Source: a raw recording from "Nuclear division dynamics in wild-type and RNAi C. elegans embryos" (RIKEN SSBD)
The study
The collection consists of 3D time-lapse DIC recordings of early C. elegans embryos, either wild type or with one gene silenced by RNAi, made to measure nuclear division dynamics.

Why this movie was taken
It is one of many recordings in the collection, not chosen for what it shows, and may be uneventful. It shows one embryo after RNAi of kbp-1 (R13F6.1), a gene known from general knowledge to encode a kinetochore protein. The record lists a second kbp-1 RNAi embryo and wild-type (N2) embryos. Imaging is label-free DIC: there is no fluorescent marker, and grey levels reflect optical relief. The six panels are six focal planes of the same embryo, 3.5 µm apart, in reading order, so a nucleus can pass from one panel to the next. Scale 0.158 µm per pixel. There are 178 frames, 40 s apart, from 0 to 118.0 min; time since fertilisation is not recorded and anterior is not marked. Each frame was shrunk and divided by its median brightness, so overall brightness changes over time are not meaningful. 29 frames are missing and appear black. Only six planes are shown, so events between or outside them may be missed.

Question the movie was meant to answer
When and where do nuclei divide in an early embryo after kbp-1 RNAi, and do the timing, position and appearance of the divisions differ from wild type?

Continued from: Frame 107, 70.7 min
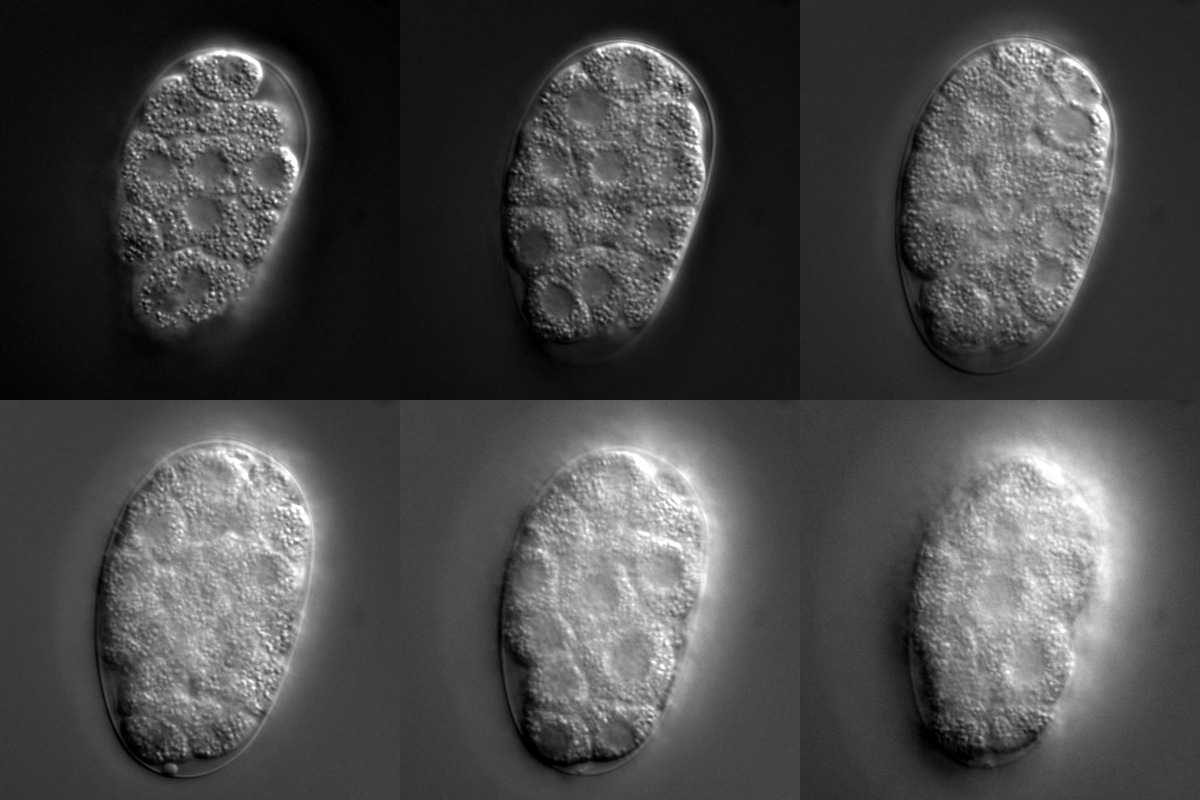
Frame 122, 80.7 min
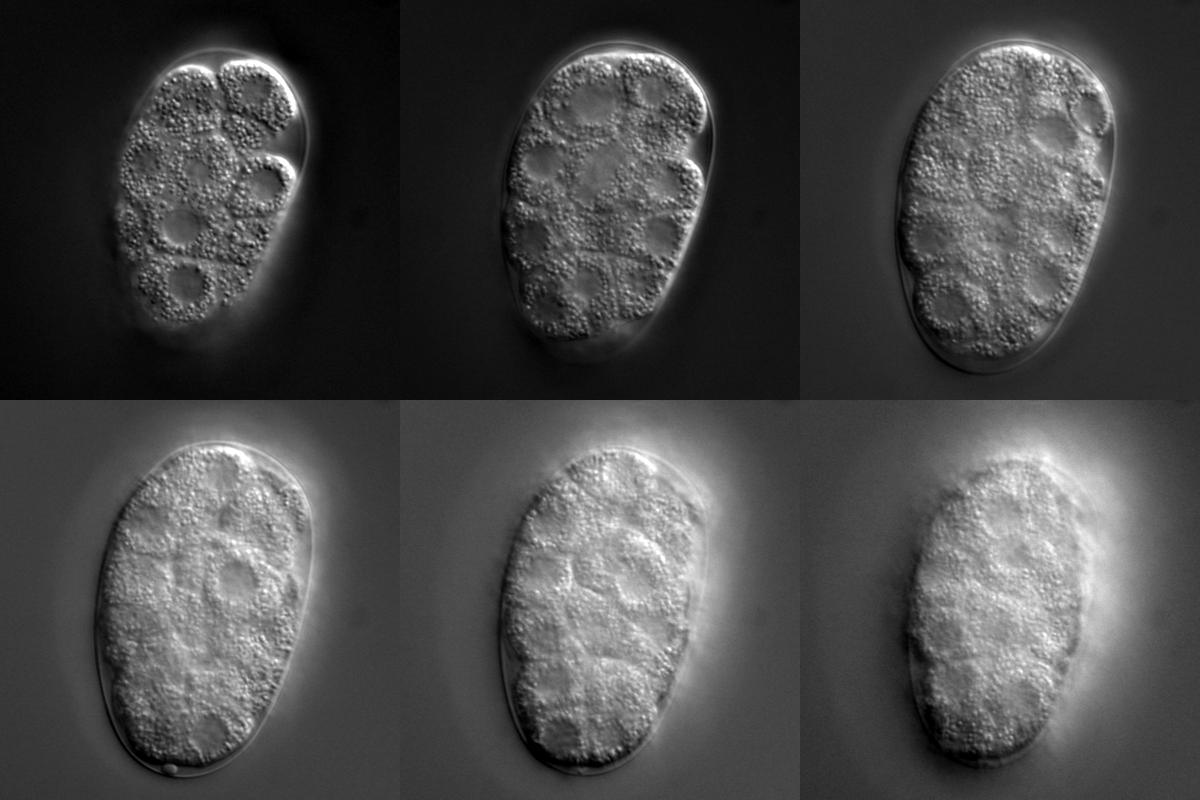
The MS daughters probably divide, bringing the embryo to about 26 cells, while the two probable E daughters begin to move inward from the ventral side. Two deep MS nuclei, one central and one ventral, are still recognisable at 72.0 min but have faded by 74.0 min, consistent with envelope breakdown. By 76.0 min a notch cuts the ventral flank and a boundary crosses the deepest plane beside a rounded posterior cell; the notch smooths out by 80.7 min. This is about 18–20 min after MS divided, although the deep daughters are hard to trace.

The E daughters stay in interphase. The anterior one's round nucleus shifts about 4 µm away from the ventral flank and rises from the fifth into the fourth plane; the posterior one's shifts about 2 µm, while probable P4 stays against the eggshell. In wild type, Ea and Ep start to internalise ventrally at the 26-cell stage, driven by apical actomyosin (PMC3583717), so this is probably the onset of gastrulation.

The AB nuclei enlarge. By 80.7 min a central upper nucleus, probably in C's anterior daughter about 20 min after C divided, has become a broad, ill-defined zone, probably at envelope breakdown, while its flank neighbours remain round. Anterior cells also round up as their notches deepen.

Single, smooth nuclei in the clearest cells still give no sign of gross missegregation after kbp-1 RNAi.

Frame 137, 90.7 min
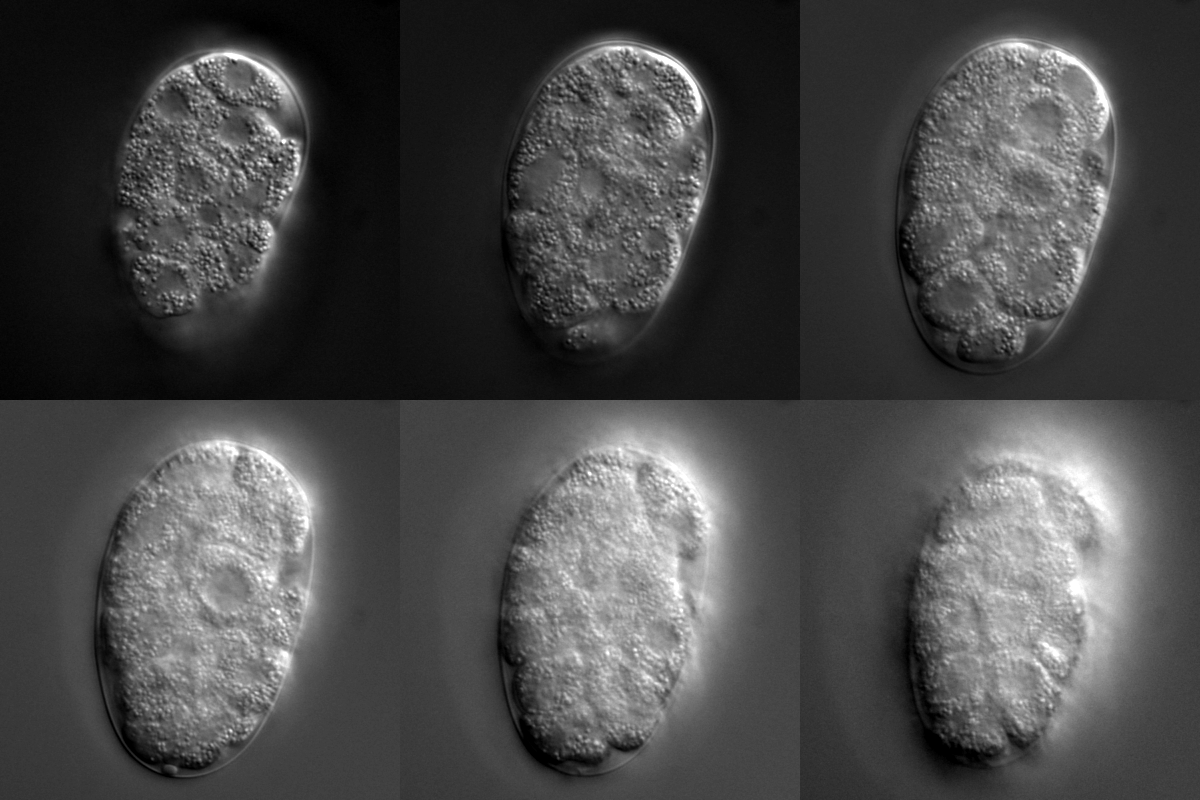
C's daughters probably divide first, then a broader mitotic wave starts, probably in the AB lineage, while the two E daughters stay in interphase and lie deeper. The central upper cell's ill-defined zone narrows by 84.0 min, and a distinct round nucleus forms by 85.3–87.3 min, so mitotic exit is not obviously delayed. This comes about 22 min after C divided. The flank neighbour stays round until 87.3 min, then blurs by 90.7 min, so the AB cells follow several minutes later.

By 90.7 min smaller cells bulge into the gap at the pole beside the probable polar body, and notches split that end in the deep planes, consistent with mitotic rounding and division.

The large, round nuclei of the probable E daughters persist in the third and fourth planes throughout. The posterior one moves about 2–3 µm further from the ventral flank. By 90.0 min both lie roughly 13–15 µm from that flank, about 40% of the way across the embryo, with smaller cells and open gaps outside them. This supports E-cell ingression, with the lengthened cycle that E daughters show around gastrulation in wild type, although cell outlines and the closing surface are not resolved.

Single nuclei in the clearest new cells still give no sign of gross missegregation after kbp-1 RNAi; the latest divisions cannot yet be judged.

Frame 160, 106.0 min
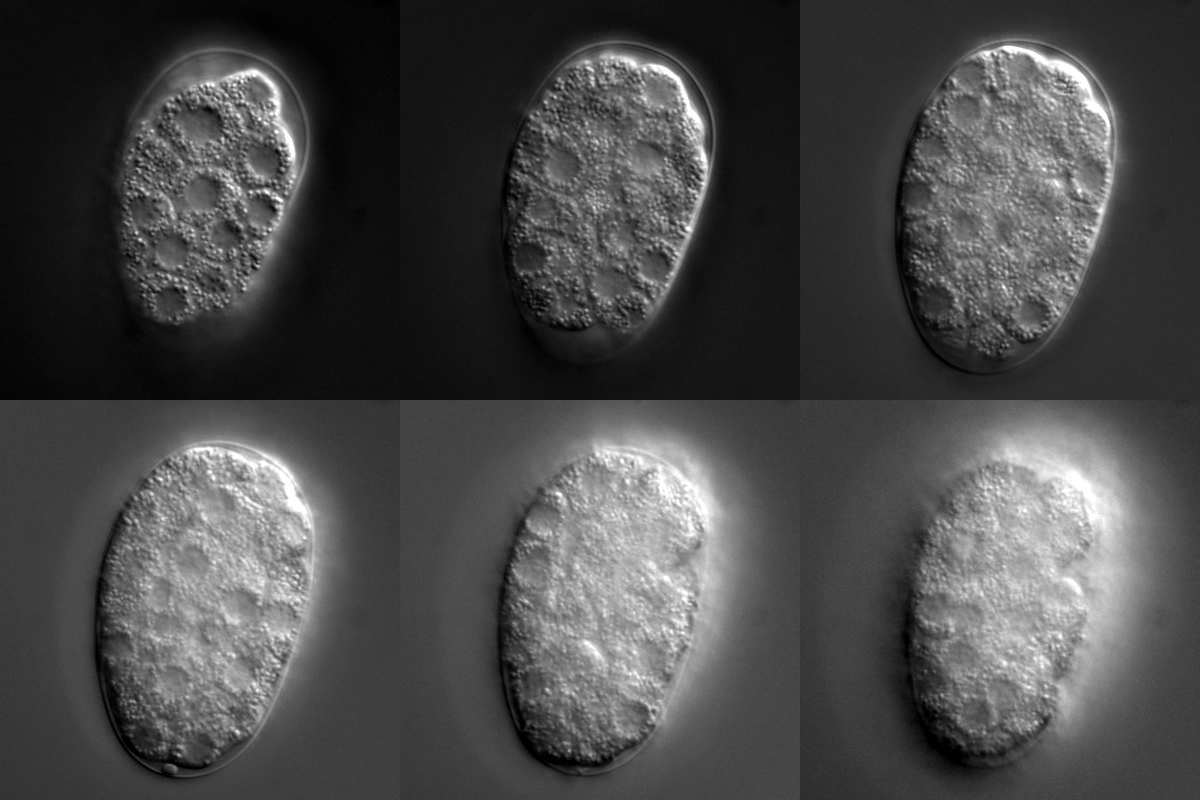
The mitotic wave finishes and most surface cells return to interphase, while the internalised probable E daughters now divide. Round, smooth nuclei re-form across the upper planes by 96.0–98.7 min and sharpen through 106.0 min. They are small and closely packed, as expected when cells cleave without growing. This round, centred near 91 min, follows the previous AB wave by about 25 min, consistent with lengthening cycles.

The large nucleus in the fourth plane fades by 93.3–96.0 min, and the one in the third plane broadens at 94.0 min and is lost soon after, so both E daughters probably enter mitosis within a few minutes, nearly 40 min after E divided. Two smaller adjacent nuclei lie in the third plane by 100.7–106.0 min and could be E progeny. The angular clear space seen centrally in the third plane from about 92.7 to 98.7 min is probably a small blastocoel or cleft rather than a nucleus.

A cleft deepens on the probable ventral flank at 93.3–98.7 min and is shallower by 106.0 min. This fits the surface closing after E-cell ingression, driven in wild type by apical actomyosin, although the covering cells cannot be traced.

The clearest cells each keep one nucleus, so kbp-1 RNAi still causes no obvious gross missegregation.

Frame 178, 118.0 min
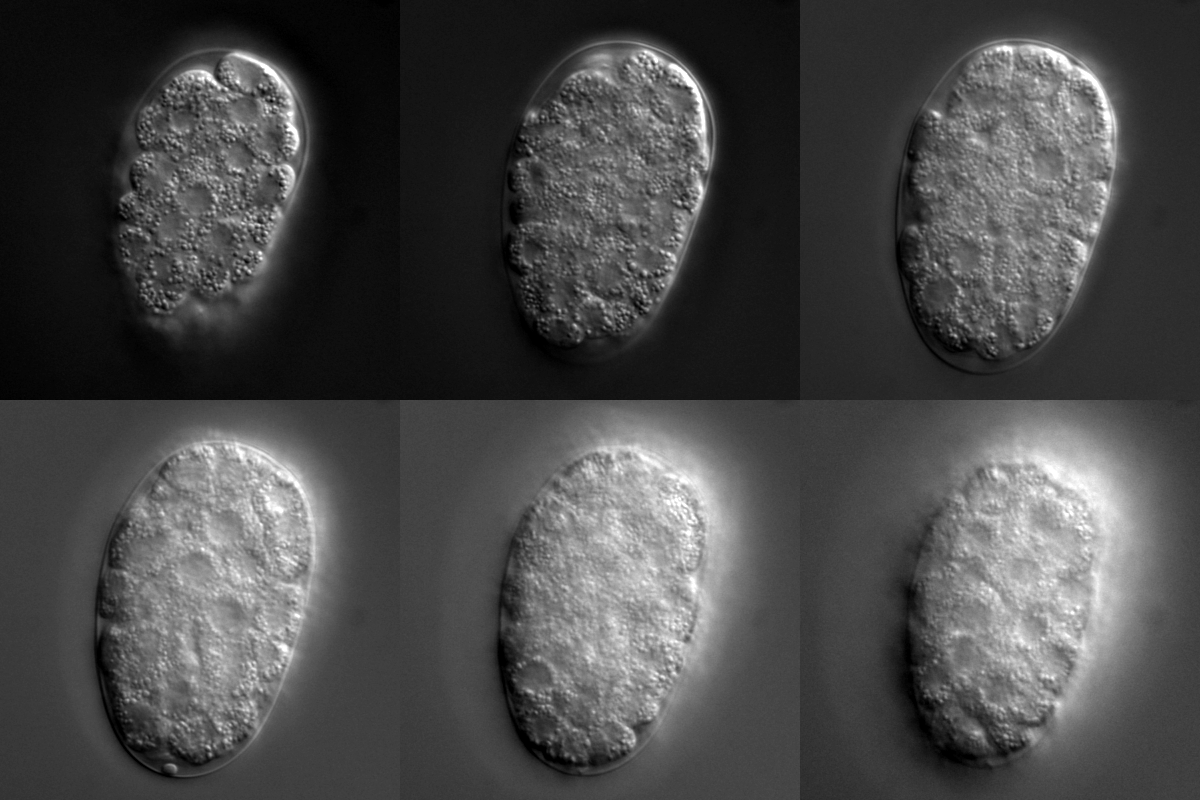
A broad set of surface cells goes through another mitosis, while several deeper cells stay in interphase. Surface nuclei are still large and sharp-edged at 108.0 min. By 114.0 min many have become broad clear zones without firm rims, consistent with envelope breakdown. Notches then deepen around the embryo as cells round up and divide, and by 118.0 min smaller, bulging cells line the flanks, some with small clear nuclei. This is probably the next AB wave, about 23–25 min after the last, but exact cell counts and lineages can no longer be followed.

Round nuclei persist in the fourth plane, as expected if interior E or MS descendants cycle more slowly. A narrow clear streak between deep cells by 116.0–118.0 min may be a cell boundary or cleft; no further inward movement can be followed among these small cells.

Divisions therefore continue to the end without obvious arrest or gross missegregation after kbp-1 RNAi. Knockdown may be weak, and DIC could miss aneuploidy or micronuclei; the youngest nuclei cannot yet be judged.

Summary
A one-cell embryo divides without growing. Each division requires envelope breakdown, spindle assembly and cortical furrowing, while polarity sets cell size, order and position. At 0 min the pronuclei lay in the probable posterior half during pseudocleavage; they met by 1.3 min and centred by 2.7 min. The zygote cleaved into AB and a smaller P1 by 8.7 min. AB furrowed at 20.7 min and P1 at 22.7 min, making the four-cell rhombus. ABa and ABp divided by 34.0 min, EMS by 38.0 min and P2 at about 41 min.

Contact remodelling shifted probable ABpl ventrally and anteriorly. The AB cells began furrowing again at about 49 min; MS, probably E, and C followed by 61.3 min, and probable P3 near 66 min. Further waves, probably AB-led, came near 66, 91 and 115 min, while some deep nuclei lagged. Where traceable, breakdown to furrowing took about 2–3 min. From about 71 to 91 min, around the 26-cell stage, the two probable E daughters' nuclei moved some 5 µm inward from the ventral side, the likely start of gastrulation; they divided near 95 min. By 118.0 min many small cells packed the eggshell.

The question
Partly. Early divisions can be timed and placed: AB then P1 (20.7–22.7 min), ABa/ABp along the viewing axis (34.0 min), EMS roughly anterior–posterior (38.0 min), P2 posteriorly (41.3 min), then the next AB round (49.3 min), MS, probable E and C (55.3–61.3 min) and probable P3 (about 66 min). Successive AB rounds were about 14, 15, 17 and 25 min apart, against 13–14, 15, 17–18 and 25 min in two N2 recordings of the same collection. Order and asymmetry also resemble published wild type, and clear nuclei were single (38.0 and 61.3 min), so no gross delay, missegregation or arrest appeared. Later divisions can be read only as waves.

The movie cannot establish absence of a kbp-1 effect: it is one embryo without a knockdown measure, DIC does not resolve chromosomes, and frames and depths are missing.

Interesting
1. The interval between probable AB rounds rises from about 14–17 min to about 25 min after 66 min. The N2 recordings lengthen in the same way, so this is probably normal development rather than a kbp-1 effect. In wild type, cycles lengthen through interphase as cells shrink (PMC4309120). I am fairly sure of the slowing, less sure of its cause. Histone-GFP lineage tracing in N2 and kbp-1 RNAi, with and without chk-1 RNAi, would test this.

2. Development continues despite targeting a kinetochore component. Knockdown may be weak, or errors may be too subtle for DIC. I am confident in the continued division, not in its cause. Measuring KBP-1 levels, imaging labelled chromosomes and spindle poles, and scoring hatching would separate these explanations.

3. Two large nuclei stay in interphase through neighbouring divisions until about 93 min while moving inward to roughly 40% of the embryo's width. In wild type Ea and Ep internalise from the 26-cell stage (PMC3583717), which fits both timing and place. Asynchrony and inward movement are fairly secure; identity is probable, since it rests on following E's division in DIC. An end-1 or end-3 reporter with membrane and nuclear markers would confirm that these are E progeny and show how the surface closes.

